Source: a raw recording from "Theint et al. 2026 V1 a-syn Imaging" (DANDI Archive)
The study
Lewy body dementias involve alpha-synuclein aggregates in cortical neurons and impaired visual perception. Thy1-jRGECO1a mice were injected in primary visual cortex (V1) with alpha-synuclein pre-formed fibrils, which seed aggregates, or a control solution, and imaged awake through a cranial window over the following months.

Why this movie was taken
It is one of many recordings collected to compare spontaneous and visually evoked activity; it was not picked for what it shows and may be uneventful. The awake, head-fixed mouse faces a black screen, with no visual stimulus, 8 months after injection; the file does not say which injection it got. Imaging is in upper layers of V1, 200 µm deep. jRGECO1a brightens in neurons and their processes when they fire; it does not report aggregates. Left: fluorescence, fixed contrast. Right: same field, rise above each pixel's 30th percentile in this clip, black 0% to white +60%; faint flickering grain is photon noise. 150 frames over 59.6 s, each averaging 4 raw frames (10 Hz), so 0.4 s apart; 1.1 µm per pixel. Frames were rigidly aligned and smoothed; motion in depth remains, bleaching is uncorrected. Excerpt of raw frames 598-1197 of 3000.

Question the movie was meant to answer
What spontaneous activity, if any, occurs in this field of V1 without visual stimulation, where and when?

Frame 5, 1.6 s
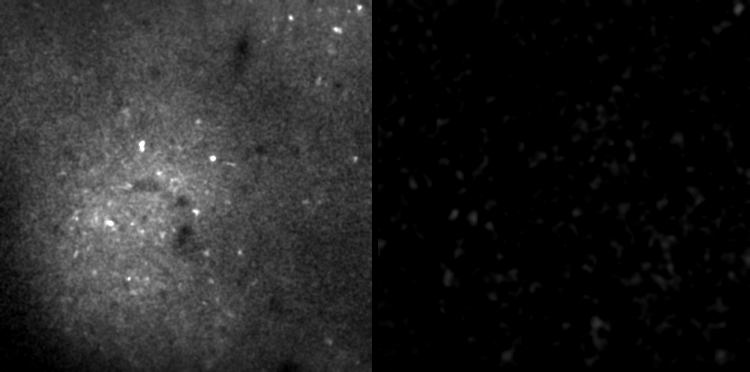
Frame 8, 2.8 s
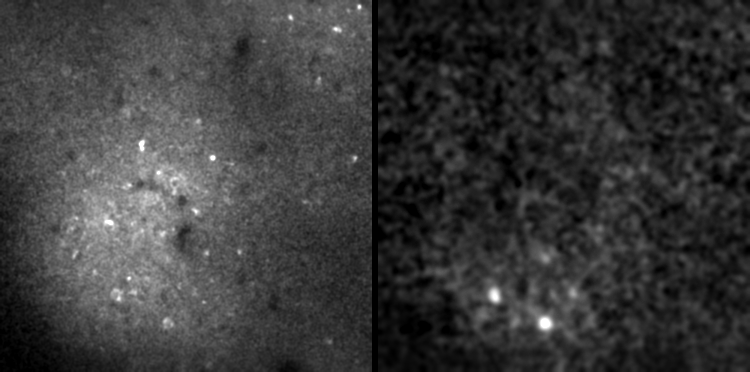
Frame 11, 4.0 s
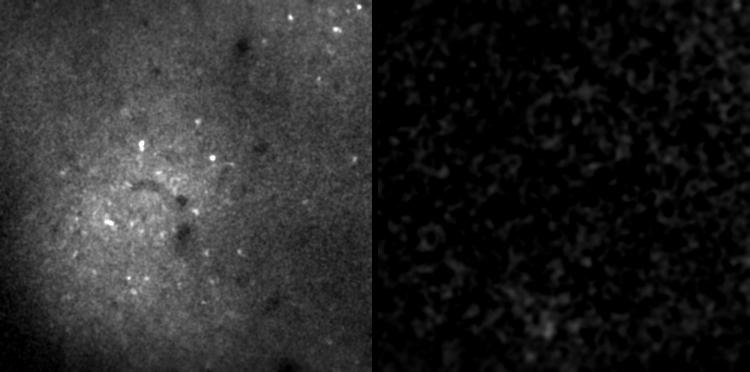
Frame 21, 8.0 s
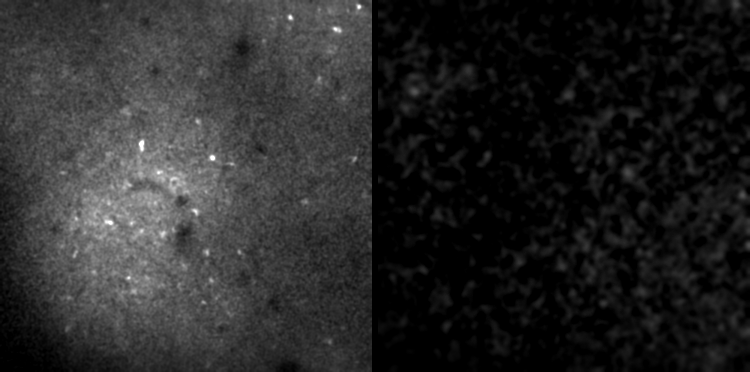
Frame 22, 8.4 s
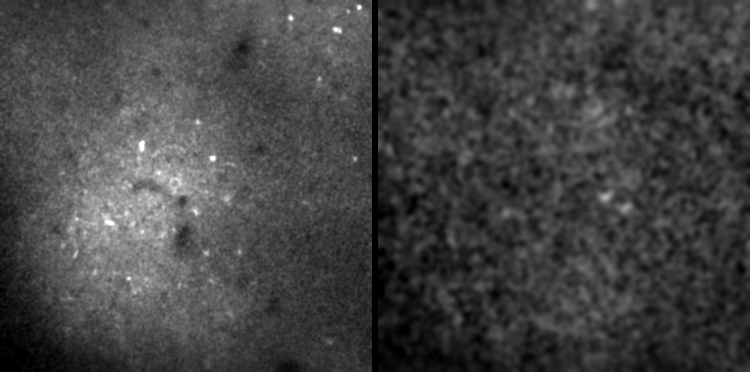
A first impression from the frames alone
The same four-cell group is co-active twice, about 46 s apart. My notes place the same four sites in the 0.4-1.2 s event and the 46.4-49.2 s event. The contact sheet shows all four raised together at 48.8 s. The cells follow different time courses, and the neuropil state differs: there was no matching surge the first time and 5-11% sustained elevation the second. Recurring spontaneous ensembles are known in awake mouse visual cortex. Whether this one reflects recurrent wiring or two arousal episodes is inference. Two occurrences among few active cells cannot exclude chance, and the second overlaps a small focus shift.

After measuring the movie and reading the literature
Same four neurons light up together twice
In a resting mouse's visual cortex, the same four nerve cells brightened together at about 0.5 seconds and again 46 to 49 seconds later; the activity is real, but two repeats cannot show that the four belong together rather than sharing two busy moments.

Two limits come first. The claim of a recurring group needs many more events and a behaviour record, and neither is available. And when the most active cell is left out, the repeat of the other three is not unusual (P 0.03-0.54 across three nulls).

What is seen is solid. Four soma-sized sites brighten together near the start of the clip and again 46-49 s later. Traces recomputed from the fluorescence panel, with a local surround subtracted, put all four above z 4 in 5 of 150 frames: 2, 3, 118, 122 and 123; at z 6 only frames 2 and 123 remain. Rises are 28-71% and then 37-85% at peak. Footprints coincide within about a pixel, and negative deflections almost never reach detection level. Three of the four cells pass z 4 in no other part of the minute; the leader also fires alone.

Focus change is unlikely. Static puncta, shift and brightness do not predict the sites, and most joint rises survive regressing them out, though two weaken in the second episode. Frame 2 also resembles the later frames outside the sites, which fits shared activity or a shared plane. The indicator decays in a fraction of a second, so the elevation of about 3 s in two cells implies repeated firing (inference).

The first reader's neuropil contrast is only partly right: the background was up 5-7% in frames 1-2, against 4-13% later. Yet of 13 background surges, all four cells joined 2, the leader alone joined 2, and none joined 9.

Whether this is an ensemble stays open. Searching over all sites and times gives P 0.0015-0.007 against uniform timing, 0.01-0.054 with permuted onsets and 0.06-0.12 when surrogates follow the field's activity rate. The second episode was the busiest of the clip, with 13-23 sites active. The rest of the field also looks alike across the two episodes, which fits a shared state as well as a group. Arousal and wiring are both untested.

Of 5 other movies, none contains these sites where they could be checked. Multi-cell recurrence beyond the rate-weighted null appears in 2 of 5, so such repeats are not special to this clip.

The source paper could not be opened. Recurring spontaneous ensembles in awake mouse visual cortex are already published (PMC8376248). This is a real but ordinary example; with the injection unknown, it says nothing about alpha-synuclein.

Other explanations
1. Shared arousal or movement state. For: background up in both episodes, episode 2 busiest of the clip, rest of field also resembles. Against: 13 background surges above 5% occur; all four sites join in 2, A alone joins in 2 (frames 8-10 and 128), and none joins in 9, including surges of 10-11% at 22-24 and 45-46. About 50%; compatible with real co-activity.
2. Coincidence among active cells. For: n = 2; three-cell test without A not significant; rate-weighted 0.06-0.12. Against: uniform P below 0.01 with all four. About 15%.
3. Depth shift. For: image correlation with the mean dips in both episodes, and residual-image correlation of frame 2 with 118/122/123 is 0.085-0.13 against a 99th percentile of 0.062; that of frame 3 is only 0.014-0.035. Such likeness can come from shared activity or a shared plane. After regressing puncta components, shift and brightness, some sites weaken in episode 2 (C z 2.6 at frame 122, D 3.1 at 118). Against: a similar dip near 23-25 shows no group; static-puncta components correlate at most 0.26 in magnitude with the sites; other residuals are z 3.9-9.3; A flashes alone. About 5%.
4. Neuropil leakage. Against: surround subtracted, 9 of 13 surges leave all sites below z 4. About 2%.
5. Branches of one neuron. Against: 56-169 um apart, soma-sized, different time courses. About 2%.
6. Duplicated frames. Against: amplitudes and timing differ. Negligible.

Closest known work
Nearest: PMC8376248 (Long-term stability of cortical ensembles, eLife 2021), passages opened, a check. Same: coactive groups recurring in spontaneous activity of awake mouse layer 2/3 visual cortex, compared with shuffled data. Differs: GCaMP6, static blue screen, sessions of 5 minutes over weeks, locomotion recorded. Left as new here: only one more example, with another indicator, a black screen and two repeats.
PMC8643497 (Brain Commun 2021), passages opened, a check. Same: awake two-photon imaging with pairwise correlations against shuffles after fibril seeding. Differs: somatosensory cortex, striatal injection; correlations raised during whisking, not in stationary epochs.
PMC6181368 (Thy1-jRGECO1a lines), passages opened, a check: half-decay 110-180 ms, so elevations of about 3 s imply continued firing.
PMC6331430 (cortical states of wakefulness): not opened, abstract in a check.

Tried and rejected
First surrogate test let time wrap round the clip end and broke up event durations; redone. Its margin-preserving null gave P 0.74-0.82 for this movie, against the ensemble reading, but it is faulty because it splits long events. A check gave no output. A fifth shared site at (12,15), near the image corner, was dropped as unreliable; with it the P values were lower (0.0025-0.005 uniform, 0.02-0.04 rate-weighted), so dropping it weakens the claim. My earlier statement that surges leave the whole group silent was wrong for A at frames 8-10 and 128. Matching the grating movie to this field failed.
PROCESSING: averaging 4 raw frames and smoothing could merge cells firing up to 0.4 s apart and hide their order, and the rigid alignment leaves depth motion, but none of these would create matching soma-sized rises at four separate sites. The 30th-percentile display did not create them, since the traces come from the fluorescence panel. The excerpt (600 of 3000 frames) makes the count of two, and the first episode's lead-in, depend on where it was cut.

